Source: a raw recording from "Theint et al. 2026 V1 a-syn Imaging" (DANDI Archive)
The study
Lewy body dementias involve alpha-synuclein aggregates in cortical neurons and impaired visual perception. The authors inject primary visual cortex (V1) of Thy1-jRGECO1a mice with alpha-synuclein pre-formed fibrils, which seed aggregates, or with a control solution, and image the awake mice through a cranial window over the following months.

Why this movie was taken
It is one of many recordings, spontaneous or with drifting gratings, made to compare activity between groups and over time. Mouse 329 is awake and head-fixed before a black screen, 5 months after injection; the file does not say which injection it had. No stimulus is given. Two-photon imaging, upper layers of V1, 200 µm deep, single plane. Left: fluorescence of jRGECO1a, a red calcium indicator that brightens when neurons fire; it does not report aggregates. Right: same field, rise above each pixel's 30th percentile in this clip, 0% (black) to +60% (white); faint flickering grain is photon noise. Pixels are 1.1 µm; each panel is about 410 µm wide. The clip is 59.6 s of a longer recording (raw frames 2214-2813 of 3000, 10 per s), 4 averaged per frame (0.4 s), so fast events are blurred. Frames are rigidly aligned and smoothed; motion in depth and bleaching are uncorrected. It was not chosen for its content and may be uneventful.

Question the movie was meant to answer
Which cells or processes in this field, if any, show spontaneous calcium activity, when, and how is it distributed in space and time?

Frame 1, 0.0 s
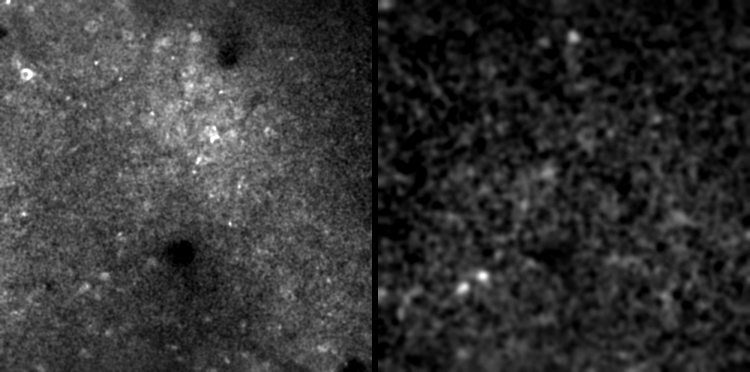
Upper-layer V1 at this depth is mostly layer 2/3, where Thy1-driven jRGECO1a labels chiefly excitatory pyramidal neurons. A spike opens voltage-gated calcium channels, and the calcium that enters binds the indicator. Fluorescence rises quickly, then falls as pumps and buffers clear the calcium; in V1 of Thy1-jRGECO1a mice it halves within about 0.1 to 0.2 s after a visual response (PMC6181368). A single brief burst can therefore come and go within one or two of these 0.4 s averages. With no stimulus on the screen, activity here should come from recurrent cortical input, thalamic drive and the animal's arousal or movement. The study asks whether seeded alpha-synuclein aggregates alter such firing, but this mouse's injection is not given, so this clip alone cannot answer that.

The tissue is a diffuse mesh of labelled dendrites and axons (neuropil) containing scattered cell bodies. Some somata look like rings because the indicator is largely kept out of the nucleus. Many pinpoint bright spots are probably indicator stored in lysosomes, which this sensor is known to accumulate in (PMC4846379) and which respond poorly. The round dark gaps are probably blood vessels, which carry no indicator.

Only a few neurons are clearly active. Two soma-sized spots about 25 µm apart, below and to the side of the central vessel, and one beside the upper vessel are well above baseline, and each coincides with a faint cell body. The brightest ring-shaped cell and the bright central cluster show little rise, so their brightness probably reflects indicator level, stored indicator, resting calcium or autofluorescence rather than current firing. Neuropil is diffusely raised by about 5% over most of the field, which suggests modest shared input.

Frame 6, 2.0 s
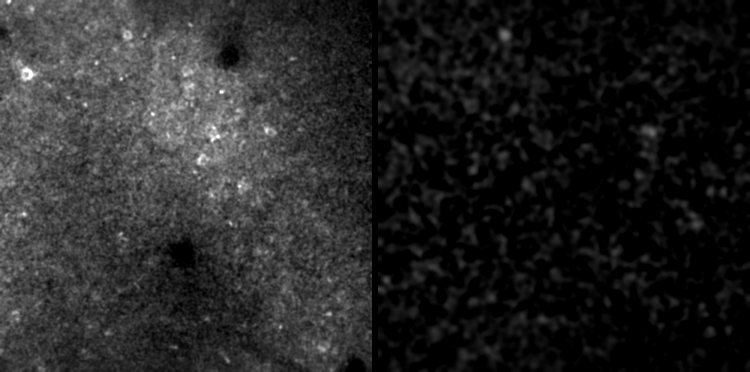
Activity passes from one small set of cells to another instead of recruiting the whole population. The three somata active at the start return to near baseline within about 0.8 s, the outer member of the lower pair first, as expected when firing stops and calcium is cleared. A ring-shaped neuron about 75 µm from the cell beside the upper vessel then takes over. It rises slightly at 0.8 s, saturates the display at 1.2 s, and is nearly back to baseline by 2.0 s. This fast rise and slower fall in a single soma suggests a short burst of spikes, and its immediate neighbours do not follow.

At 1.6 s extra signal appears along one edge of the brightest ring-shaped cell while the ring itself moves by less than 1 µm, so a neighbouring process or weak firing is the likelier source. Neuropil, raised over most of the field at 1.2 s, stays up at 1.6 s only on that cell's side and has dimmed by 2.0 s. The cell bodies and pinpoint spots keep their outlines through this change, so it probably reflects waning shared input, with one region lagging the rest.

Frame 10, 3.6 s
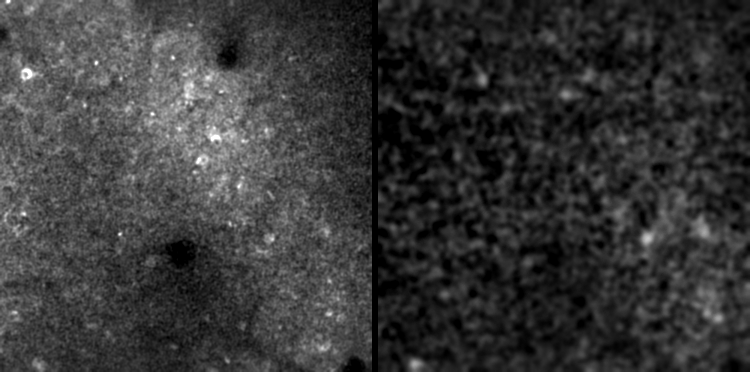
The network stays sparse, but several scattered neurons now become active almost together, followed by a more regional rise. By 2.8 s a soma near the lower corner on the side of the brightest ring-shaped cell saturates the display, then fades over the next 0.8 s, as expected for a short burst and calcium clearance. One spot within the central cluster peaks at the same time and has largely faded by 3.2 s, so that cluster, quiet earlier, probably contains a neuron that can fire. A compact source near the opposite far corner builds from 2.4 s and peaks at 3.2 s, and could be a small soma or a process.

At 3.6 s the neuropil brightens over much of the field, most strongly (by about 10%) across a patch over 100 µm wide beyond the central vessel, including two soma-sized spots about 60 µm apart. Shared synaptic input to this patch would explain that. Vessel edges, pinpoint spots and resting cell bodies hold their positions and outlines, so a change of imaging depth is an unlikely cause; a ring that newly stands out is better read as a neuron starting to fire.

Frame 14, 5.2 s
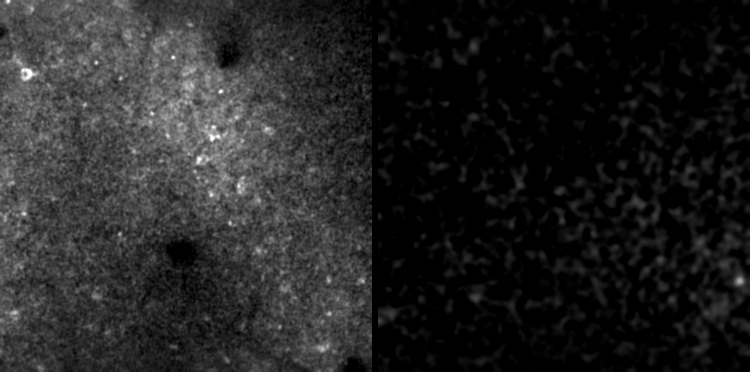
The network has a brief, widespread rise at 4.0 s, then drops to its lowest level so far by 5.2 s, with individual neurons still taking turns. At 4.0 s the neuropil brightens by about 10 to 14% over most of the field and by about half as much near the brightest ring-shaped cell, while the two somata from the 3.6 s patch fade. Two spots about 15 µm apart, slightly raised at 3.6 s, now saturate the display; one is the compact source already active at 3.2 s, and they could be neighbouring neurons or two parts of one cell. Another spot near the opposite edge rises with them. All three have largely faded by 4.4 s, which fits a brief burst seen with this fast indicator.

The brightest ring-shaped cell and the pinpoint bright spots keep the same outlines from 3.6 to 5.2 s. Refocusing would have changed them, so the rise and the later darkening are best explained by shared input to dendrites and axons arriving and then ceasing. A small source near the outer edge, weak at 4.8 s, brightens at 5.2 s while its surroundings dim, so single cells or processes can fire independently of this shared signal.

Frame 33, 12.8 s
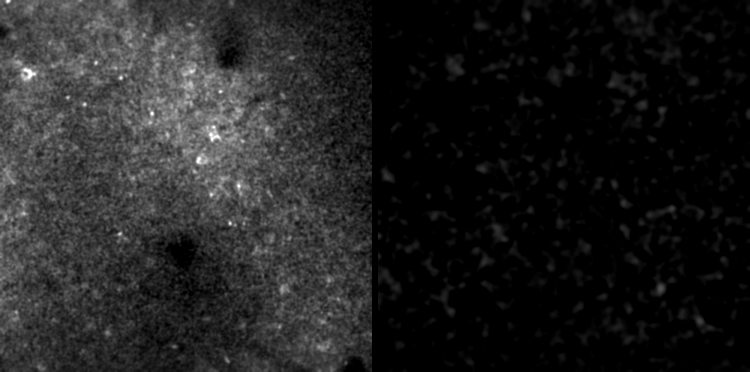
The network recovers from the 5.2 s low through small sets of neurons taking turns, plunges briefly at 9.2 s, and rebounds with its strongest single-cell response so far. At 6.4 s the neuropil is relatively raised on the side of the brightest ring-shaped cell. By 7.6 s the ring-shaped neuron that fired at 1.2 s nearly saturates the display again, with a weaker spot about 40 µm away and another at the near edge. Its return at the same place points to separate bursts from one cell. At 8.4 s a different soma about 75 µm from the brightest ring lights up alone.

Neuropil rises over most of the field at 8.8 s, then falls at 9.2 s to about 8% below its usual level. At 9.6 s it rebounds by over 10%, except beyond the central vessel. The lower member of the central cluster, a dim ring at rest, fills with signal together with a short process, and a second soma about 70 µm away saturates too. A cell body and its dendrite brightening together is what a strong burst should produce. By 10.0 s the cluster cell is again a ring slightly above baseline, and several somata are up instead, mostly on the brightest ring's side. At 10.4 s these fade as a soma beyond the upper vessel appears; none stands out at 11.6 s.

At 12.8 s the neuropil darkens almost everywhere while the cell outlines stay the same, so this is probably a real lull in input.

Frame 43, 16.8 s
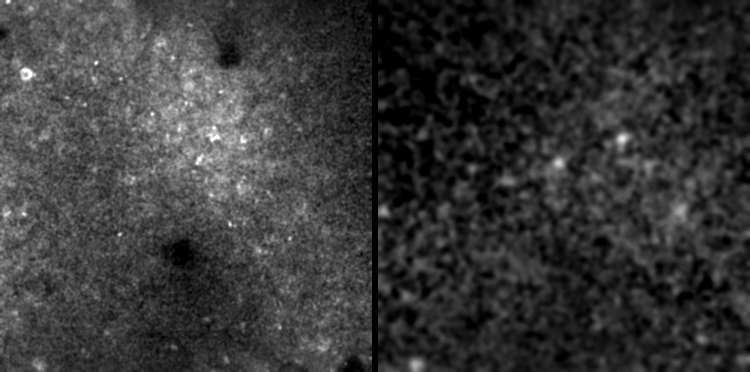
The network sinks to a deep low at 13.2 s, lets two single neurons fire in near-silence, then builds a broad rise together with a few others. At 13.2 s neuropil is about 10% below its usual level. At 13.6 s the lower member of the central cluster, about 30 µm from the cluster's centre, brightens strongly with a short process while its surroundings stay dark, and is nearly at baseline by 14.0 s. This is the cell that filled at 9.6 s. Its return in the same form and the unchanged outlines around it point to a second burst, and the rapid fall fits the fast indicator. At 14.4 s a soma about 60 µm from the cluster brightens just as strongly and is gone by 14.8 s.

Faint neuropil signal is strongest on the side of the brightest ring-shaped cell at 14.4 s. The neuropil then rises on the opposite side at 16.0 s and over most of the field by 16.8 s. Two somata about 75 µm apart light up with it, as do one at the far edge and a weaker patch; the 13.6 s source does not. Shared synaptic or arousal-related input could raise the neuropil while driving only some cells past threshold.

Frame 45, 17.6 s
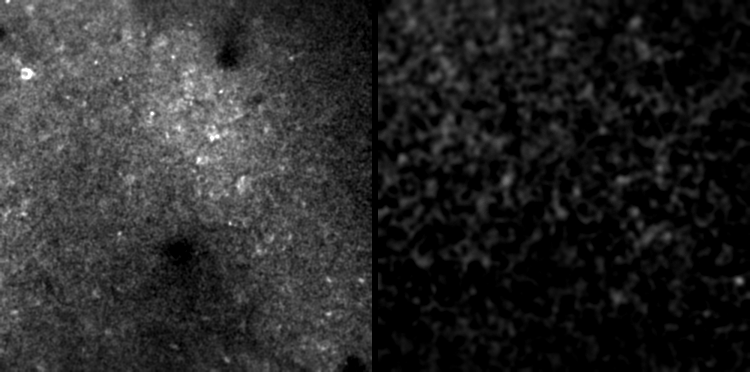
The broad rise ends within about 0.8 s, and activity briefly passes to a few other neurons before the network falls quiet. By 17.2 s the neuropil has dimmed over most of the field, and the two somata 75 µm apart, the far-edge cell and the weaker patch are near baseline. A soma about 60 µm from one of that pair, only slightly raised at 16.8 s, brightens strongly, as do two sources at opposite edges of the field. The first soma and one edge source fit neurons driven late in the same shared input.

By 17.6 s these too have faded, with only a weak remnant at one edge. Faint neuropil signal persists mainly on the side of the brightest ring-shaped cell. Losing most of the signal in 0.4 s is what this indicator should show once firing stops, and the brightest ring and other resting cells keep their outlines through all three frames. The hand-over from one set of cells to another is therefore probably real.

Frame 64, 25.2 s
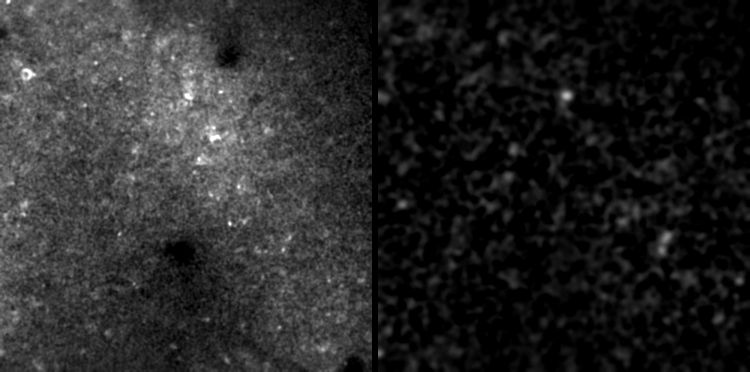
The network shows weak diffuse rises between periods of sparse activity in a few neurons. At 18.8 s the neuropil brightens by about 5% over nearly the whole field but no soma stands out, as expected if weak shared or arousal-related input reaches dendrites and axons without strongly firing local cells. A similar rise at 20.8 s comes with two somata.

Two small sources about 90 µm apart on the side away from the brightest ring-shaped cell brighten at 21.6 s, one where the edge remnant was at 17.6 s. At 22.0 s the soma that fired at 14.4 s brightens again with a smaller spot about 45 µm away, while the inner 21.6 s source is still fading. At 22.8 s these have faded, and an irregular spot roughly midway between the ring-shaped cell and the central cluster rises, possibly a soma with a process. Neuropil signal shifts to the ring-shaped cell's side at 24.0 s.

At 25.2 s a soma about 50 µm from the central cluster brightens; it is the one that fired with the cluster cell at 9.6 s. The inner 21.6 s source returns as a close pair. Reuse of the same sites at fixed positions, with unchanged resting outlines, favours separate bursts in the same neurons.

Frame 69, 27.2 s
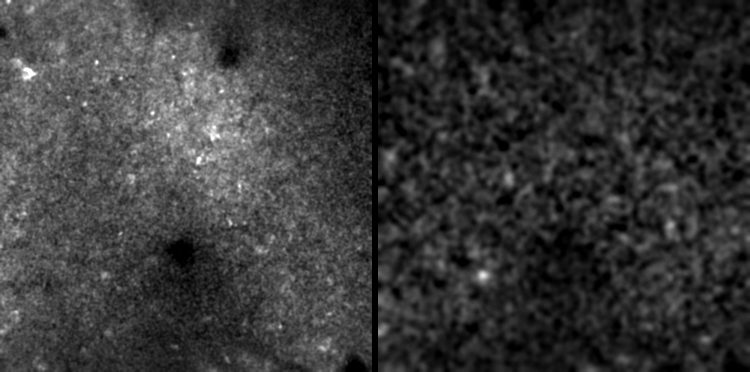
The network stays sparse, with one repeatedly active site dominating before a diffuse rise begins. The soma near the central cluster fades over 25.6 to 26.0 s. Meanwhile one member of the close pair, weak at 25.6 s, saturates the display at 26.0 s while its surroundings stay dark. It is still bright at 26.4 s, and its partner rises only weakly. This site was also active at 21.6 s, so a neuron or process firing in separate bursts is the likeliest source. It is compact enough to be part of a soma or a dendrite.

By 26.8 s the source is nearly gone, an ordinary fall for this indicator once spikes stop. At 27.2 s the neuropil brightens by about 6% over most of the field, along with a soma about 85 µm from the central vessel, on the opposite side from the earlier source. This soma is one of the pair active at 0.0 s, so it probably fires in separate bursts. Weak shared or arousal-related input could raise the neuropil while strongly driving only this cell. The brightest ring keeps its shape, so a depth shift need not be invoked.

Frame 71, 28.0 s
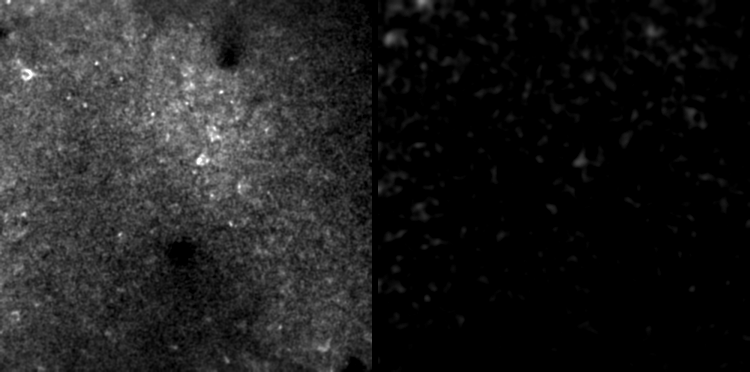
The diffuse rise ends in two steps, and the network drops into another lull. By 27.6 s the neuropil has dimmed across the field and the soma that fired at 27.2 s keeps only a faint remnant. Falling input and calcium clearance explain this decline.

By 28.0 s neuropil is 4 to 10% below its usual level, most strongly beyond the central vessel and least near the brightest ring-shaped cell. That cell, the pinpoint bright spots and the cluster keep their resting shapes; the lower cluster member simply stands out as a dim ring against darker neuropil. The diffuse signal is therefore lost without the fixed structures moving out of focus, which points to a real withdrawal of shared input to dendrites and axons. Two sources about 50 µm apart near the ring-shaped cell's corner rise modestly and may be weak firing.

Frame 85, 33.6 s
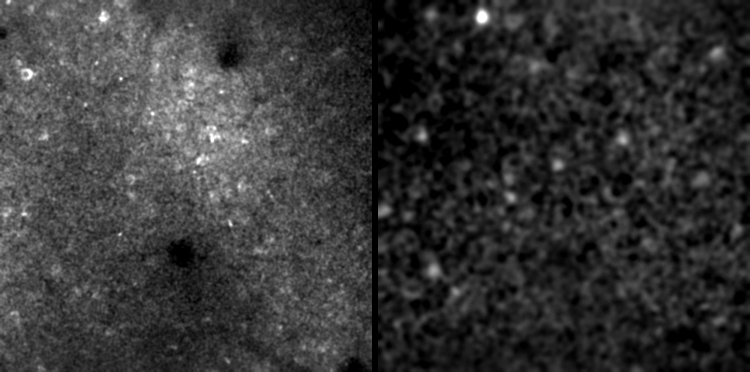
The network bottoms out at 28.4 s, shows weak, uneven activity with one strong burst, falls dark again at 32.8 s, then activates its most widely scattered set of neurons so far. At 28.8 s a soma about 55 µm from the brightest ring-shaped cell rises alone. By 30.0 s it has faded, and neuropil rises mainly on the side away from the ring, along with the upper member of the central cluster and a pair about 27 µm apart. At 30.4 s the neuropil dims, yet the soma about 60 µm from the cluster that fired at 14.4 and 22.0 s saturates the display, then is nearly silent by 30.8 s. A third burst from this cell, with its surroundings dark, is clear single-neuron firing. At 31.6 s two distant somata stand out.

At 32.8 s neuropil is about 10% below its usual level with cell outlines unchanged. It rebounds by about 15% within 0.4 s, so shared input probably returned abruptly. At 33.6 s neuropil stays raised over most of the field, a soma about 100 µm from the ring, weak at 33.2 s, saturates the display, and at least eight other scattered sources rise, including both members of the pair about 75 µm apart that joined the 16.8 s rise. Shared or arousal-related input could drive this, recruiting more local cells than earlier rises did.

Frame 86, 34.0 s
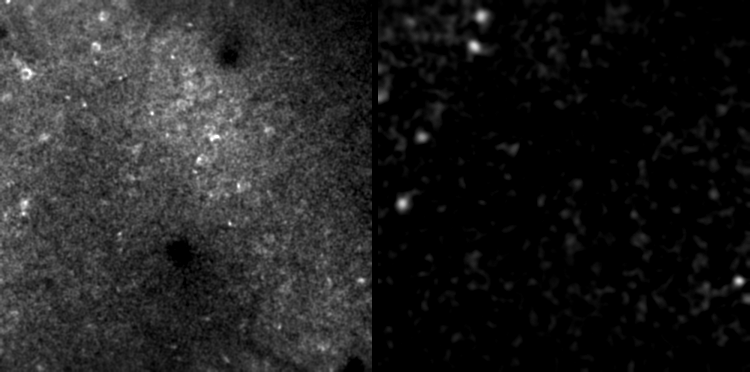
The diffuse rise collapses within 0.4 s, and activity narrows to a few neurons, mostly on the side of the brightest ring-shaped cell. The soma that saturated the display at 33.6 s dims but stays clearly above baseline, as expected for calcium clearance after a strong burst. A weaker soma about 70 µm from the ring-shaped cell also persists, while most of the other scattered cells are back near baseline.

Three sources brighten as the neuropil darkens: a soma about 30 µm from the fading one, another about 145 µm from the ring-shaped cell, and a small source at the opposite edge. The two somata were also active together at 10.0 s, so they may share an input. All three could be neurons recruited late by the same drive. Neuropil drops by over 10% while resting outlines and pinpoint spots hold, which suggests that shared input stopped abruptly while these cells were still firing.

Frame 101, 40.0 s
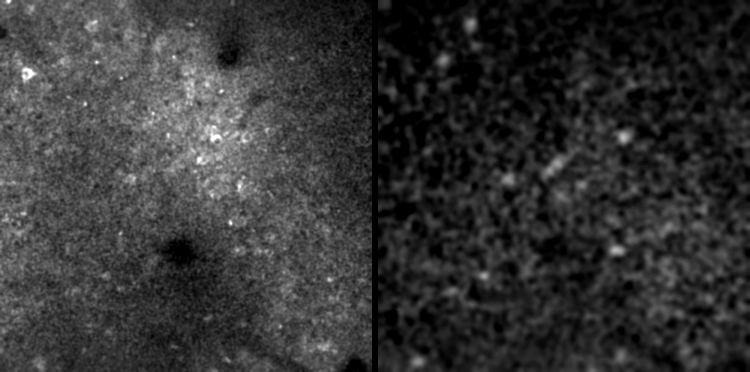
The network keeps a few neurons of the last set firing, sinks to its deepest silence yet at 36.8 s, then recovers into a diffuse rise with scattered active neurons at 40.0 s. At 34.8 s the soma about 145 µm from the brightest ring-shaped cell saturates the display, and two cells of the 34.0 s set, about 30 and 70 µm from that ring, brighten again with it. It still saturates at 35.2 s after the others have faded, and is gone by 36.0 s. Lasting well over a second, with a second peak, it must have fired repeated spikes. The joint return of these neurons suggests a common drive.

Weak neuropil signal covers the field at 36.0 s, then falls by over 11% within 0.4 s. The ring, cluster and pinpoint spots keep the same outlines across this drop, so abrupt loss of shared input is the best explanation.

Neuropil recovers slowly through 39.2 s, while one soma between the ring and the cluster fires at 37.2 to 37.6 s. At 40.0 s several soma-sized spots rise moderately, with an oblique streak about 35 µm long beside the cluster, probably a dendrite lying in the plane. The streak runs over one site of the pair 75 µm apart that was active at 16.8 and 33.6 s, and the other site rises too, so these two repeatedly join the same diffuse rises.

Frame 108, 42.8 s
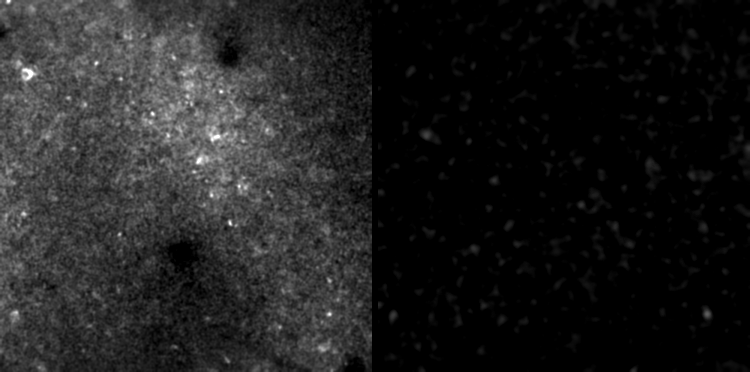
The network moves from the scattered 40.0 s set to one very strong burst in the central cluster, then a diffuse rise and another lull. One soma from that set, about 35 µm from the upper part of the cluster, dims at 40.4 s and brightens again at 40.8 s beside a partner about 30 µm away, which fits repeated weak firing. The streak lingers faintly, supporting a real process.

At 41.2 s the lower member of the cluster saturates the display as a filled soma with a short lit process, is still saturated at 41.6 s as the neuropil dims, and is a faintly raised ring again by 42.0 s. It is the same cell, with the same process, as at 9.6 and 13.6 s. Filling of soma and dendrite for about 0.8 s fits a train of spikes, and the final fall is normal for this indicator.

At 42.4 s neuropil rises mainly on the side away from the brightest ring-shaped cell, with two sources about 33 µm apart, as shared input could produce. At 42.8 s neuropil falls by over 12%, the steepest drop so far, while resting outlines stay sharp and unchanged, so this looks like sudden loss of shared input.

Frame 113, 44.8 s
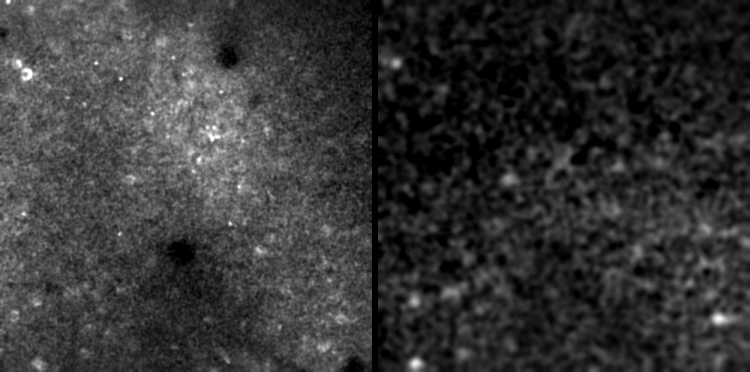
The network comes out of its silence one neuron at a time, before diffuse activity returns. A soma about 100 µm from the central cluster, toward the brightest ring-shaped cell, lights at 43.2 s and is weak by 43.6 s; it is the one that fired at 37.2 to 37.6 s. The soma about 145 µm from the ring-shaped cell, the repeated firer of 34 to 35 s, then peaks at 43.6 s and fades. At 44.0 s a weaker, elongated source rises, followed at 44.4 s by a ring-shaped soma about 30 µm away, already active at 17.2 s and still faintly raised at 44.8 s. These spots fade over about 0.4 to 0.8 s, so brief, separate bursts are likely.

Neuropil rises from 44.0 s, dips, then strengthens at 44.8 s, mainly on the side away from the ring-shaped cell, where a source with a short tail, probably a soma with a process, brightens strongly. The lower-edge soma that fired at 2.8 s is up too. Regional shared input could drive both. A separate small soma about 15 µm from the brightest ring, faint at rest, also brightens while the ring itself does not change, so this is probably a neighbour firing.

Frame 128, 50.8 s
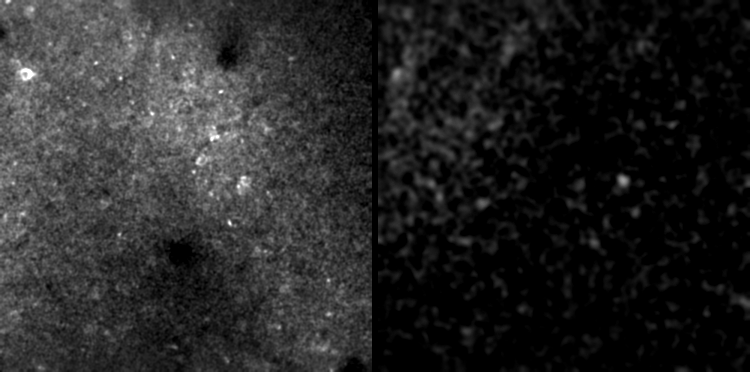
The network passes from isolated neurons to its longest regional episode so far, then back to sparse, weak activity. At 45.6 s the neuropil is near its usual level but several scattered somata stand out, including two about 55 µm apart beside the central vessel. At 46.0 s neuropil on the side of the brightest ring-shaped cell jumps by over 10% and stays 7 to 11% up until 47.6 s, while the side beyond the central vessel hardly changes. Four neurons brighten strongly at the start, including the soma near the cluster that fired at 9.6 and 25.2 s and another raised since 45.2 s. Others take over: a soma about 70 µm from the upper vessel saturates the display at 46.8 s, more join at 47.2 s, and one near the brightest ring follows at 47.6 s. Regional shared input lasting about 2 s, recruiting local cells in turn, would explain this.

Part of the central cluster brightens at 48.0 to 48.4 s. A soma about 100 µm from the cluster, raised at 44.8 and 45.6 s, brightens again at 48.8 s, which suggests separate bursts. The compact source near the far edge strengthens from 48.0 to 49.6 s, as repeated spikes would produce.

By 50.8 s neuropil persists mainly on the ring's side. The soma about 60 µm from the cluster that fired at 14.4, 22.0 and 30.4 s brightens there amid darkness; with that history, a weaker burst is the likeliest cause.

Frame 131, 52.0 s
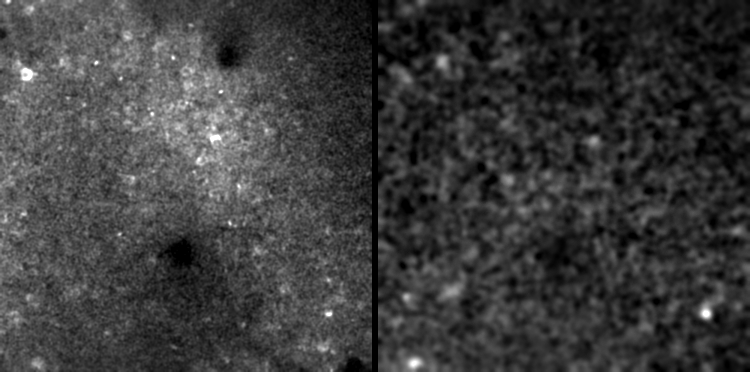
The network comes out of the 50.8 s darkness through diffuse activity first, with individual neurons following. At 51.2 s weak neuropil signal returns over most of the field and few somata stand out. By 51.6 s the compact source about 175 µm from the central vessel, toward the far lower corner, is strongly raised again after its activity at 48.0 to 50.0 s. A soma about 100 µm from that vessel, on the opposite side, rises with it and is slightly weaker at 52.0 s; it is the one that fired at 48.8 s. The compact source stays bright while the lower-edge soma, faintly raised at 51.6 s, saturates the display and the neuropil strengthens further, to about 8% above its usual level. That soma also fired at 2.8 and 44.8 s. Shared or arousal-related input could build up in dendrites and axons before pushing a few distant cells past threshold. The sustained and stepwise rises favour real firing.

The 50.8 s soma near the cluster is back to its dim resting outline by 51.2 s, as expected after a short burst with this indicator. The brightest ring stays in place throughout.

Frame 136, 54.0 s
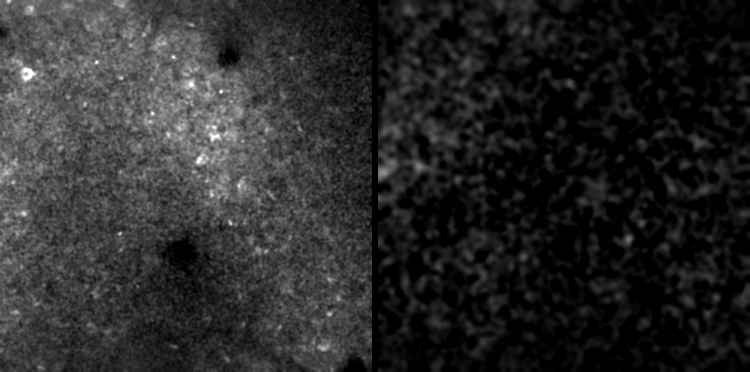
The network keeps its diffuse activity going for almost a second while the leading neurons change, then falls to a quieter level. The lower-edge soma is dimmer but still raised at 52.4 s and nearly gone by 52.8 s. The compact source far from the central vessel stays near saturation at 52.4 s and is only somewhat weaker at 52.8 s. Together with its earlier brightness, that slow course fits repeated spikes, since a single burst would fade within about 0.4 s. At 52.8 s, while neuropil is about 8% up, an elongated source about 65 µm beside the central vessel rises, along with a soma about 50 µm from the faded lower-edge one. They could be late recruits of the same shared input.

By 53.2 s both are nearly gone and the neuropil has dimmed across the field. The brightest ring and its surroundings keep their shape over this step, so waning input is the best explanation. At 53.6 s the cluster's lower member stands out as a bright ring with a modest rise, well short of the filled soma and process seen in its bursts; weak firing is possible. By 54.0 s weak neuropil signal persists mainly on the brightest ring's side, strongest at the near edge.

